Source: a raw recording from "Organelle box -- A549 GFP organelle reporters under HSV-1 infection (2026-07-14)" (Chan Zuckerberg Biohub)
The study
Live A549 human lung adenocarcinoma cells, each well carrying one GFP-tagged organelle marker, are left uninfected or infected with mCherry-tagged herpes simplex virus 1 (HSV-1) at MOI 3 and filmed on a spinning-disk confocal.

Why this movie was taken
It is one of 17 uninfected fields for this marker, for comparison with 32 infected fields; nobody chose it for what it shows. Four panels show one field. Top left: GFP-tagged ATP1B3, a plasma membrane marker (maximum projection, which may not span the cells' whole depth). Top right: label-free phase, one plane. Bottom left: the virus's mCherry channel, one plane; no virus was added to this well. Bottom right: Hoechst (DNA), one plane. There are 7 frames, at 0, 3, 6, 9, 12, 15 and 18 h after virus was added to the infected wells; 0.351 µm per pixel. Cells can move, divide or detach unseen between frames. Fluorescence is shown at fixed contrast with gamma 0.7, and the brightest parts can saturate. Bleaching, drift and focus are not corrected. Fields of one well may overlap and are not independent replicates.

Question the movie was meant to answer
Without virus, what happens to the ATP1B3 signal, the cells and their nuclei over 18 h, as a baseline for the infected wells?

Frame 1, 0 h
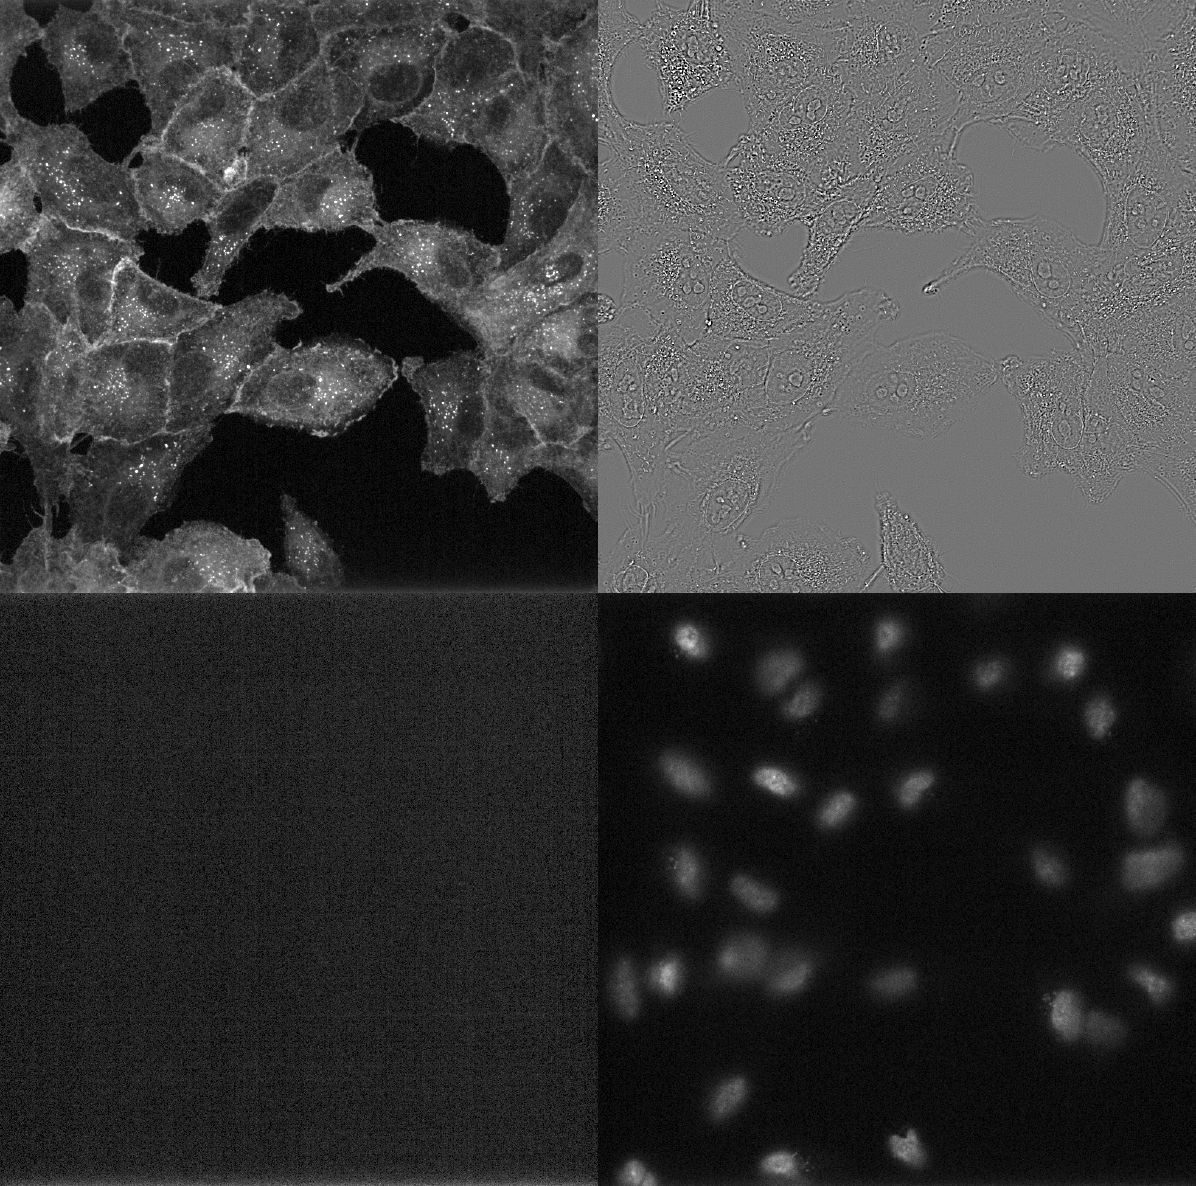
These A549 cells are a lung epithelial line carrying GFP on ATP1B3, the β3 subunit of the Na⁺/K⁺-ATPase. In other work, β subunits pair with the catalytic α subunit in the ER, which lets the pump leave for the Golgi and cell surface. There it exports three Na⁺ for every two K⁺ imported, and is gradually endocytosed and recycled or degraded. The infected wells ask whether HSV-1 disturbs this traffic and the cells' shape; this well shows what the cells do unaided.

At the start, the cells form a healthy-looking, incomplete sheet. ATP1B3 lines the cell-cell contacts most strongly, where two membranes abut and stand upright, and it spreads as a dimmer haze over each cell and marks the ruffled free edges. Most cells also hold bright puncta, often clustered beside the nucleus, probably endosomes or lysosomes carrying the tagged subunit, though Golgi-related carriers are possible. Cells bordering the gaps extend tapered processes and broad lamellae, suggesting that they can migrate into open space. Phase shows flat, spread cells with distinct nucleoli, and the roughly 30 Hoechst-stained nuclei are mostly smooth interphase ovals, with no clear mitotic figure. The mCherry channel holds only background, as expected without virus.

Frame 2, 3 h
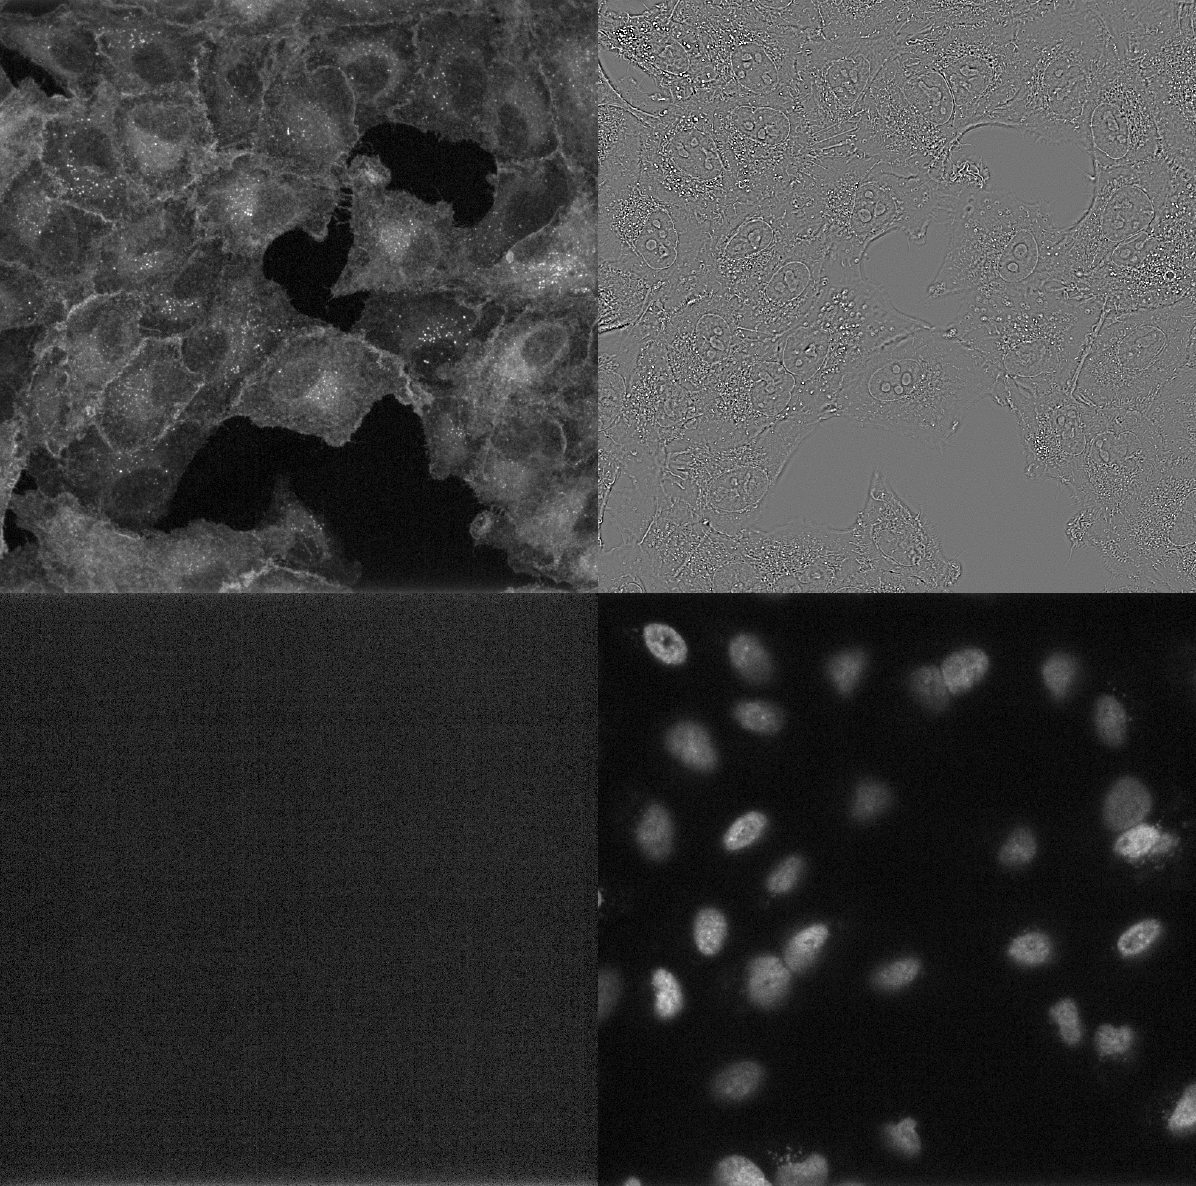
The cells are spreading and crawling into the open space, so the cell-free area falls from about a quarter of the field to a seventh in 3 h and most smaller gaps have closed. The bright spindle-shaped cell between the central and lower openings, already anchored to the sheet at one end, has flattened and joined its free tip to the neighbour ahead, sealing the slit that almost linked the two openings. The cell with the long tapered process now has a broad edge. It touched the cell opposite at 0 h, but the two bodies have drawn apart, and fine ATP1B3-lined fibres span the new cleft, so these are more likely retraction fibres than filopodia reaching across. About 30 nuclei remain and none looks mitotic, so spreading and migration, probably driven by actin-based protrusion, explain the closure better than division.

ATP1B3 puncta are smaller and dimmer, and contacts less sharply outlined, while the surface haze persists. The signal per covered area falls by about a tenth, yet the sum over the field does not, as expected if the same cells spread over more ground. Altered endosomal traffic, bleaching or a focus shift could each add to the loss of sharp puncta, so this is not clear evidence of protein loss. Hoechst nuclei look crisper, probably partly from focus; a few are lobed or notched. The mCherry channel remains at background.

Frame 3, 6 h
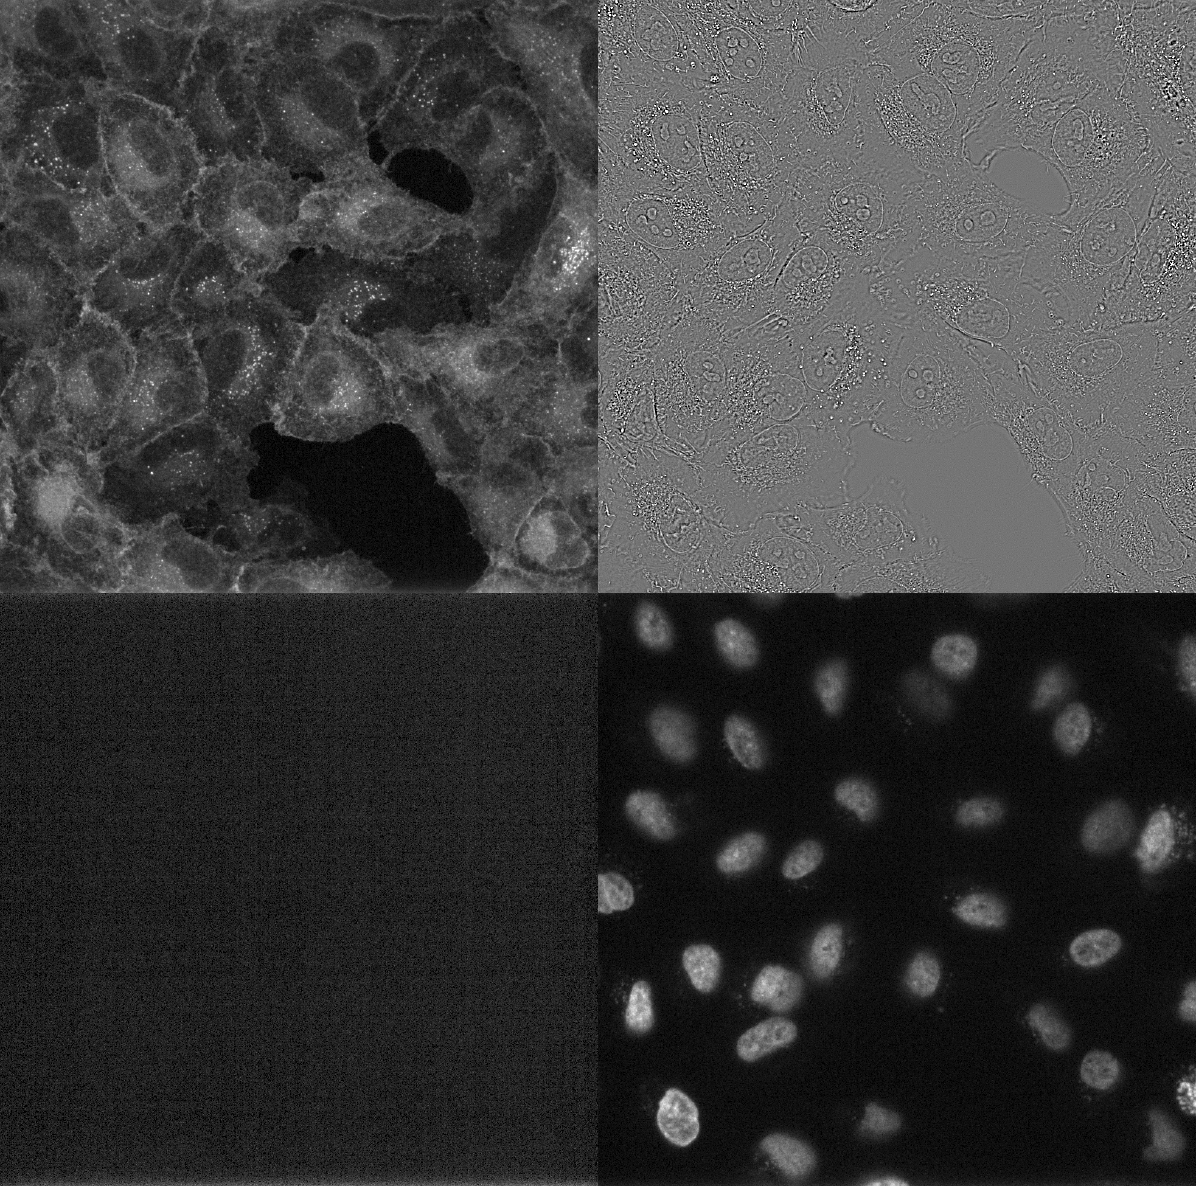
The cells keep closing the sheet by spreading and crawling, leaving about 8% of the field open. The dim-ATP1B3 cell beside the middle gap appears to have moved its nucleus toward it and spread a thin, faintly labelled lamella that fills most of it, leaving slivers. Neighbours have narrowed the upper gap and sealed most of the cleft once spanned by fibres. The large lower gap has shrunk mainly where a thin, dim lamella advances along its left side. The dimness probably reflects low reporter expression as well as flatness.

One cell, cut by the right edge of the field, has probably entered mitosis: its Hoechst signal is very bright and gathered into coarse clumps, as in late prophase or prometaphase, although a dying nucleus cannot be excluded from a partial view. Close to 40 nuclei are in view, up from about 30. Cells migrating into the field and divisions missed between frames could both contribute.

ATP1B3 puncta stay dimmer and contacts softer than at 0 h, so the weakening seen at 3 h has lasted; flatter cells, trafficking, bleaching or focus could each explain it. Puncta form arcs beside nuclei, and in two cells a dense ATP1B3 mass sits beside the nucleus, as a Golgi or recycling compartment might. mCherry remains at background.

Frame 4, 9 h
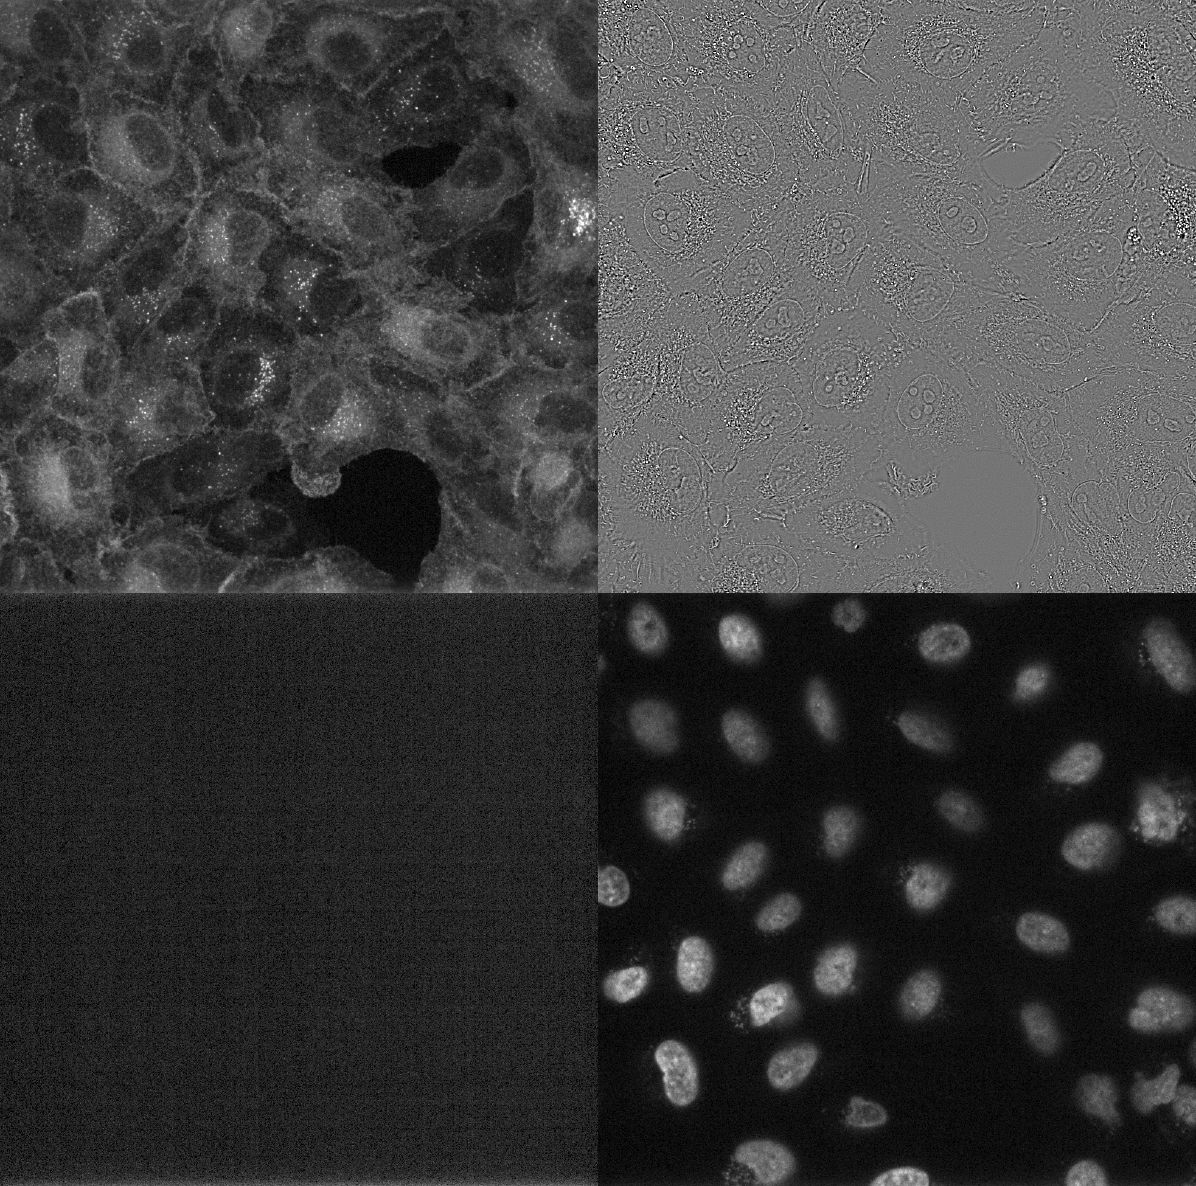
The cells are still closing the sheet by crawling and spreading. They have sealed the slivers left around the middle gap, narrowed the upper gap, and advanced into the lower gap from several sides. At the lower gap's edge, the dim-ATP1B3 cell's lamella extends further, and a rounded, ruffled ATP1B3-rich lobe protrudes into the space, probably an actin-driven protrusion from a neighbouring cell.

ATP1B3 outlines fewer contacts sharply, perhaps because cells have flattened and overlap, though focus could contribute. In several cells ATP1B3 puncta form compact perinuclear clusters. Some lie on the same side of the nucleus as tiny Hoechst specks, which are probably dye trapped in acidic compartments. This modestly favours endosomes or lysosomes, but other clusters lack specks.

Roughly 40 nuclei are present, no more than at 6 h, and none is clearly mitotic, so migration still explains closure best. At the lower right edge the clumped nucleus is gone. Two intact nuclei, one deeply indented, now abut near its place and there is no condensed debris, which fits a completed division better than death, though these nuclei cannot be traced back with confidence. Higher on the right edge, one nucleus looks more irregular beside very bright ATP1B3 clumps, which were already dense at 6 h, possibly a stressed cell. mCherry remains at background.

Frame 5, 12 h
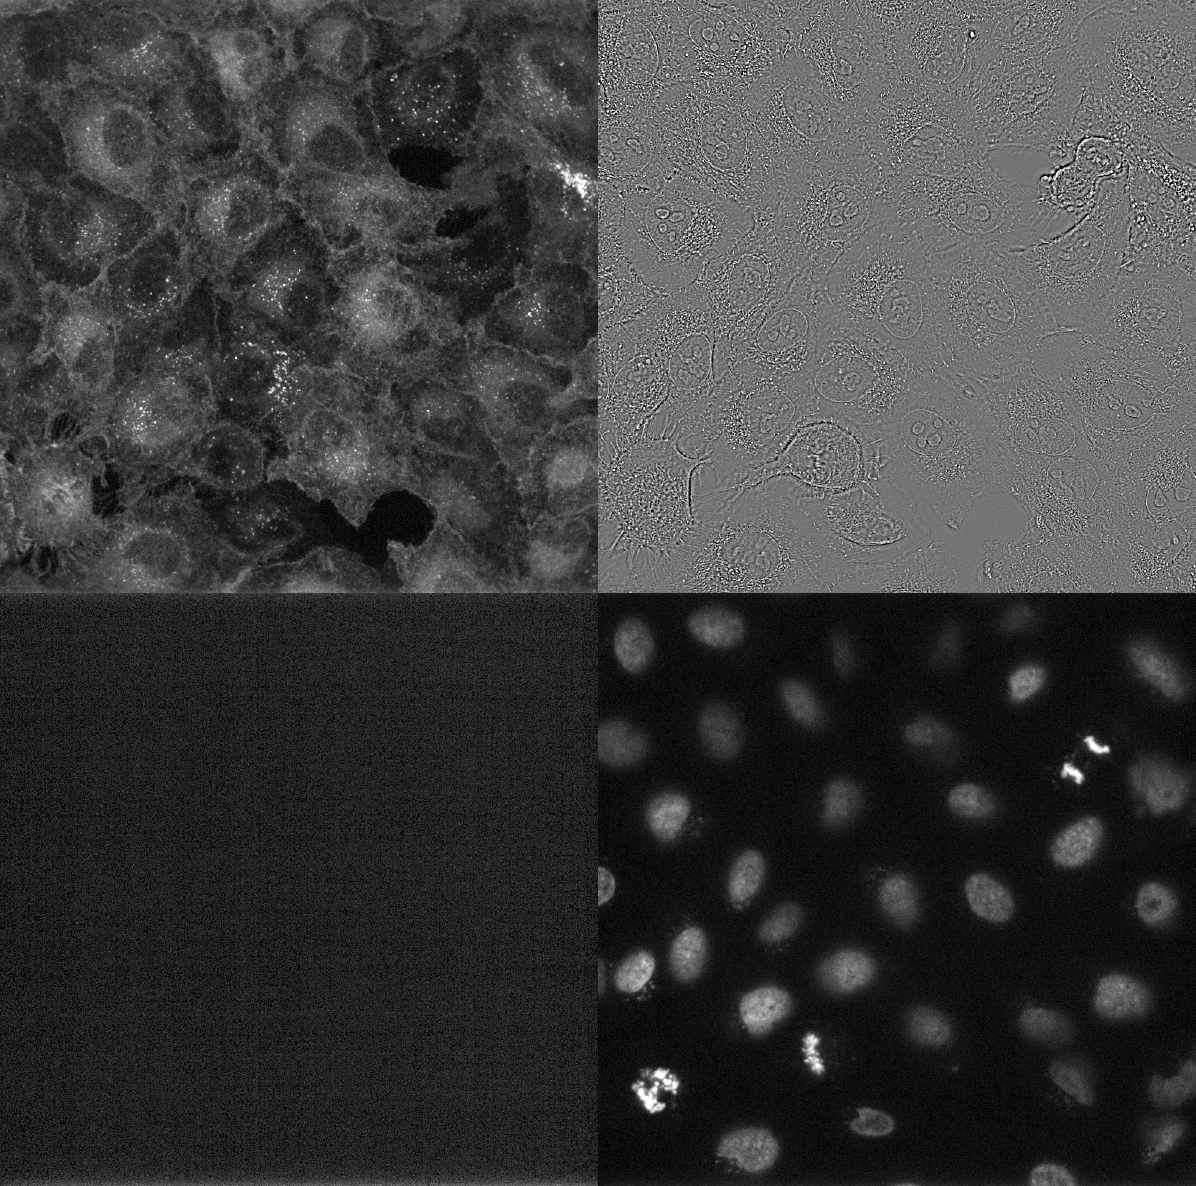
Three cells are in mitosis at once, so the uninfected cells are plainly proliferating as well as migrating. Near the lower left, a cell has condensed its chromosomes into a clumped ring, probably prometaphase. Another, beside the lower gap, has aligned them in a metaphase plate. A third, by the upper gap, has separated two chromosome sets and is pinching between them in phase, consistent with late anaphase and cytokinesis. Each lies close to an interphase nucleus seen at 9 h, its likely precursor.

Dividing cells pull in their edges as they round up, probably through actomyosin tension and loosened adhesion; in other cells, focal adhesions are dismantled at mitotic entry, which allows rounding and leaves retraction fibres (PMC9106588). The prometaphase cell keeps ATP1B3-lined retraction fibres, with new clefts beside it, and openings also appear near the other two. Meanwhile, neighbours keep narrowing the original lower gap.

Interphase cells retain ATP1B3 on their surfaces and in perinuclear puncta. The irregular right-edge nucleus and its bright ATP1B3 clumps persist without clear death. mCherry remains at background.

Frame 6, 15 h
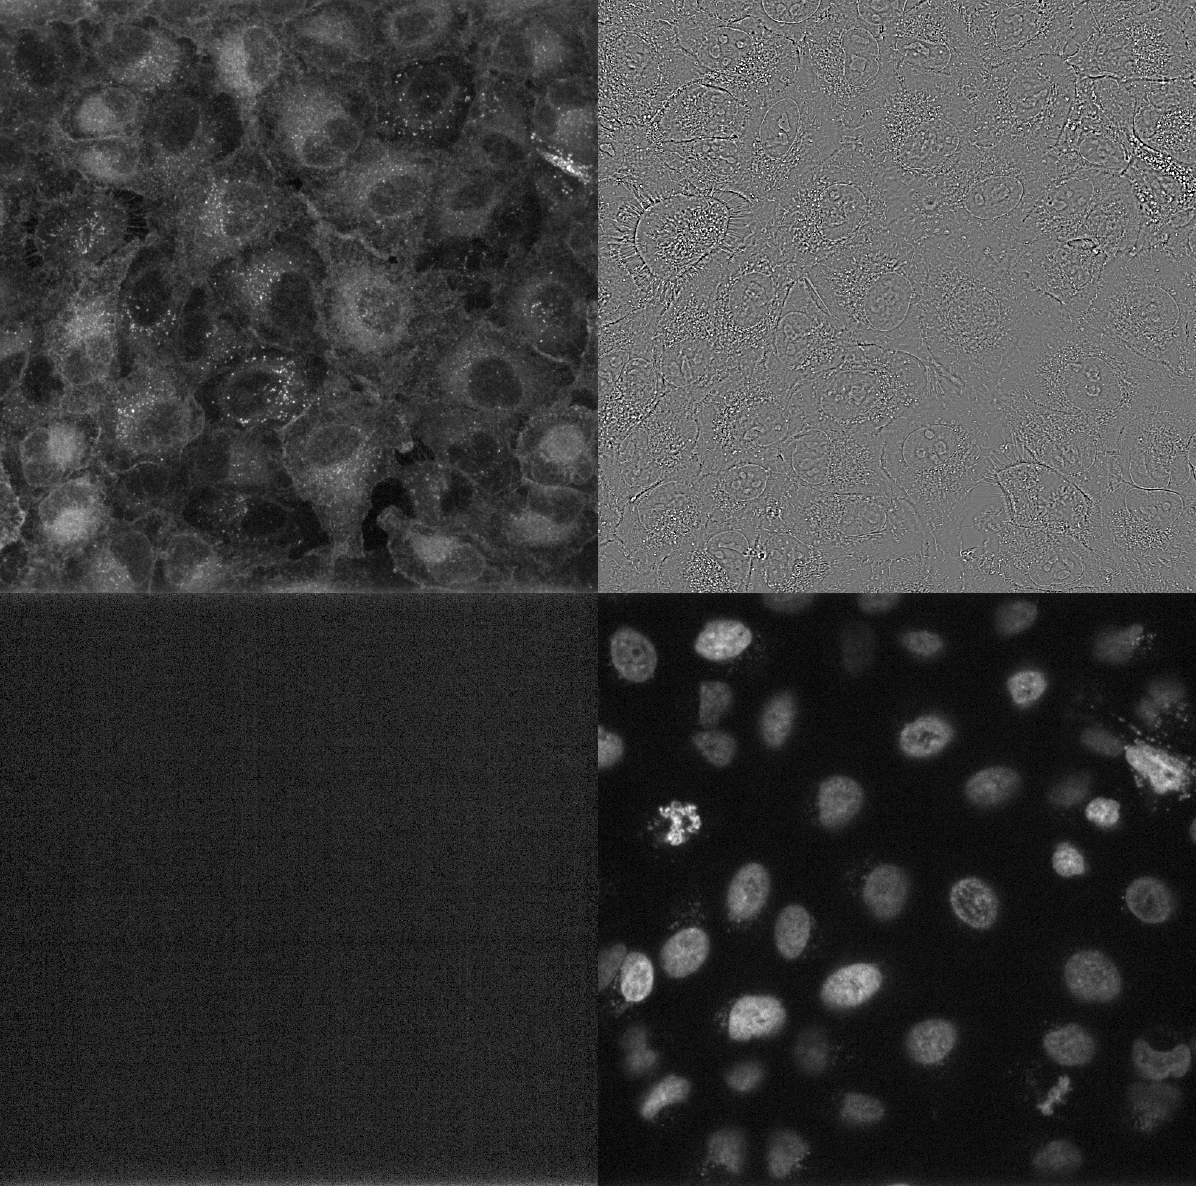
The cells are completing divisions and starting new ones. The late-anaphase pair by the upper gap has become two small, compact daughter nuclei. Near the lower left, two compact ATP1B3-rich cells probably descend from the prometaphase cell, and two modest nuclei flank the former metaphase plate. Another pair, with flattened facing edges, replaces a single nucleus at the upper left, so that cell divided entirely between frames; a pair near the bottom edge may have done the same.

A cell at the left is now in prometaphase, rounded on retraction fibres, and condensed chromosomes mark another at the lower right. About 45 nuclei are present, so division now clearly adds to crowding. Respreading daughters and crawling neighbours have nearly closed both gaps.

ATP1B3 gathers beside several indented nuclei, including some probable daughters. Golgi or recycling compartments re-forming after mitosis could explain this, but similar pools were already present at 6 h, before most of these divisions, so they are not a mark of daughters alone. The right-edge ATP1B3 clumps are drawn into a streak beside a bright, irregular nucleus with scattered Hoechst specks, suggesting stress or possible death. mCherry stays at background, except for a barely detectable trace at these clumps. With no virus added, this is probably autofluorescence or bleed-through.

